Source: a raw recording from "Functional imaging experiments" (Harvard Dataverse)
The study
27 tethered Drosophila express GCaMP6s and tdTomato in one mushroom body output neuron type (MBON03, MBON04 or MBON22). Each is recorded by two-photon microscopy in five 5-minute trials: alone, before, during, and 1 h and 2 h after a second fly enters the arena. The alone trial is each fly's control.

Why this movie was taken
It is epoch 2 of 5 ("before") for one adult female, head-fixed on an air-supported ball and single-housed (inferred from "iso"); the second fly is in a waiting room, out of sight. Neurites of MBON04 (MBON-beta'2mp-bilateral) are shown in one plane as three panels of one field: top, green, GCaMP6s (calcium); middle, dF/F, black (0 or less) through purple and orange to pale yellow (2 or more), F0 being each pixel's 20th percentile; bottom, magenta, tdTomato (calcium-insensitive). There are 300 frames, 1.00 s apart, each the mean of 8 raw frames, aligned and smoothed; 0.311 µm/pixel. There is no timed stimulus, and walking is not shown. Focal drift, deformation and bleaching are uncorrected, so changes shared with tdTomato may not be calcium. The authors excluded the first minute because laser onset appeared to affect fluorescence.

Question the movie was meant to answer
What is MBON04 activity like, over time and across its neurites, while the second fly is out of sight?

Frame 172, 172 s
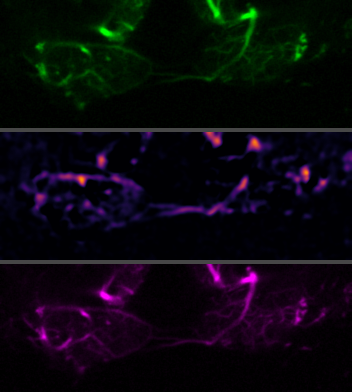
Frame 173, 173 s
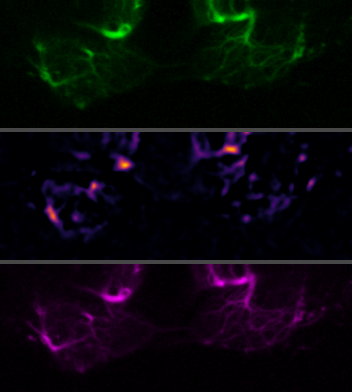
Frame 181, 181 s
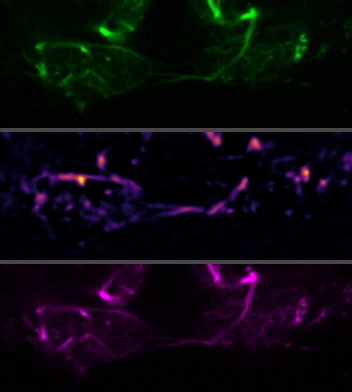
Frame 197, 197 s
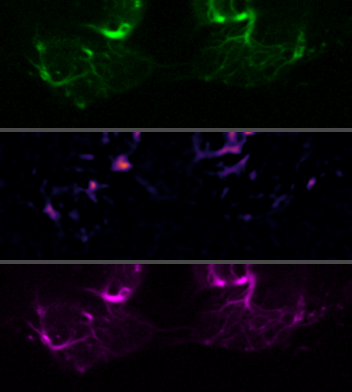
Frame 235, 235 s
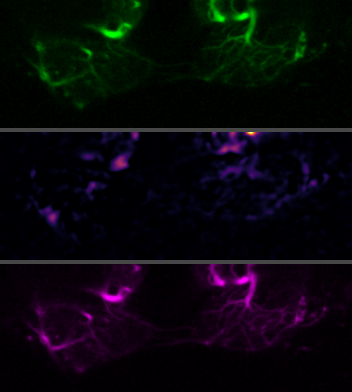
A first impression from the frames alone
MBON04 calcium is flattest during repeated brain displacement and rises again as the cycles stop. Seen: from about 175 to 230 s the mesh GCaMP6s/tdTomato ratio stays within a few percent. Over the same period the long branch, the thick neurite's lower stretch and the crossing processes repeatedly enter and leave the plane in both proteins. From about 231 s both meshes step up by roughly 5 to 10%, and a run of rises follows through 237, 257, 268 and 292 s. Earlier rises of 10 to 25% occurred with the tissue mostly steady. Inference: a behavioural or internal state with repeated body or proboscis movement may coincide with low drive to MBON04. Repeated proboscis extension has been described in a sleep stage of tethered flies in other work, so a rest-like state is one speculative reading; feeding-like or postural effort is another. This is a single episode in one fly, so it could be chance.

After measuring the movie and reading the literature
Memory neuron falls quiet during rhythmic brain shifts
For about a minute one fly's memory-output neuron stopped its usual calcium fluctuations while the brain was repeatedly pushed to and fro; three of five flat spells found in this fly's five recordings came with such shifting, but most spells of shifting had ordinary calcium, so the cause is open.

What is not known comes first. The fly's behaviour is not visible, the behaviour movie could not be opened, and only one fly was available. So the cause of what follows is untested, and the pattern is claimed for this fly only.

MBON04's fine mesh normally fluctuates together in both hemispheres, three to five transients a minute in every epoch. In the 'before' trial this lapses. After a large transient at frame 162 the GCaMP/tdTomato ratio runs down with a time constant of about 9 s, then lies flat to frame 230 with about 1% residual and little left-right correlation. After the first minute, no other 55-frame stretch in five movies is comparable. All nine mesh tiles are below their comparison blocks, two only modestly; the two thick-neurite regions show no change.

In the same minute the tissue shifts between two planes about every 8 s in both proteins, so this is movement. Movement does not seem to create the flatness: the ratio ignores position (r = -0.07), and elsewhere the same planes carry nearly normal fluctuations. Two cautions remain: variability is a little lower in the extreme plane, and jumps leak slightly into the ratio. Averaging eight raw frames hides sub-second events and smoothing lowers noise, but both apply equally to the whole movie, so they cannot create one flat minute. Rigid alignment leaves out-of-plane motion, the main optical risk.

Is the quiet tied to the movement? Flat stretches after the first minute number five in this fly's five trials, and three come with cycling. Pooled, they contain more plane jumps than chance (9.8 against 4.4 per minute, p = 0.004; p = 0.02 without this bout), but the threshold was chosen after looking and the bout alone is borderline. Conversely, eight of eleven cycling windows have ordinary calcium, and displacement predicts low variance in none of the other four trials. The first reader's refutation test, cycling with normal fluctuations, is therefore met for the general claim. Calcium returns at frame 231 on an excursion, not after the cycles end, yet onsets in this trial are no nearer to jumps than chance.

A real lapse is well supported; a shared behavioural state is a fair guess and chance is about as likely. Nearest known is lower brain-wide activity in rest and grooming than in walking. Sleep is unlikely: quiet sleep needs minutes of inactivity, and rhythmic proboscis extension also occurs awake, although this neuron group promotes wakefulness. The record does not mention it and no source paper was found. The archive's treadmill file would be the deciding test.

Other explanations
A. Displacement or processing hides fluctuations (about 0.08). For: |dratio| is somewhat lower at z<-1.5 in all three epochs that have it; jumps leak slightly into the ratio (0.0106 against 0.0073 in the bout); few same-plane frames lie outside the bout in this movie (2 at z<-1.5), and z is only approximately comparable across trials. Against: the bout visits both planes and is flat in both; 'during' frames at z<-0.8 have |dratio| 0.019-0.025.
B. Chance overlap of a lapse and movement (about 0.4). For: 8 of 11 cycling windows not flat; no general correlation. Against: pooled p = 0.004, 0.02 without the index bout.
C. Rest- or sleep-like state with rhythmic proboscis extension (about 0.07). For: wake-promoting neuron group; quiet sleep has lower activity, with rhythmic extensions. Against: quiet sleep follows about 5-10 min of inactivity, this bout starts seconds after a large transient; rhythmic extensions also occur awake.
D. Pause in walking, or grooming (about 0.3, overlaps the best explanation): brain-wide activity is lower in rest and grooming than in walking. Untested.
E. Bleaching or laser onset (<0.03): far from onset, abrupt recovery.

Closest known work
Nearest: PMC10168698 (opened, passages): brain-wide calcium rises in walking relative to rest and grooming. Same: activity depends on behavioural state. Differs, and left as new: one identified MBON, a discrete minute-long lapse, and rhythmic brain shifts in the same minute.
PMC4273436 (opened, passages) and PMC4637407 (opened, passages): the MBON group containing MBON04 is wake-promoting. Differs: activation and sleep assays; no spontaneous imaging with movement in the passages read.
PMC12188248 (opened, passages): deep sleep with rhythmic proboscis extensions, which also occur awake. Differs: LFP, no MBON.
PMC10619980 (opened, passages): quiet sleep lowers calcium activity, typically after 5-10 min. Differs: drug-induced, somata brain-wide.
PMC5704022, PMC12148942: seen in search only, not opened.

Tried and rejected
Focal plane as sole cause of flatness. Global rule 'more displacement, less calcium variance' (absent in 4 of 4 other epochs). Movement-triggered exit as a special feature: onsets near jumps are not enriched in 'before' (p = 0.74) or 'alone' (0.21), mildly in the other three (p = 0.013-0.026), which may be arousal or motion leakage. First 22 s of 'before' as another instance: flat and displaced, but confounded with laser onset, which also flattens 'during' fr 6-22. My first wording that every tile halves and that the tissue is mostly held in one plane: corrected by checks.

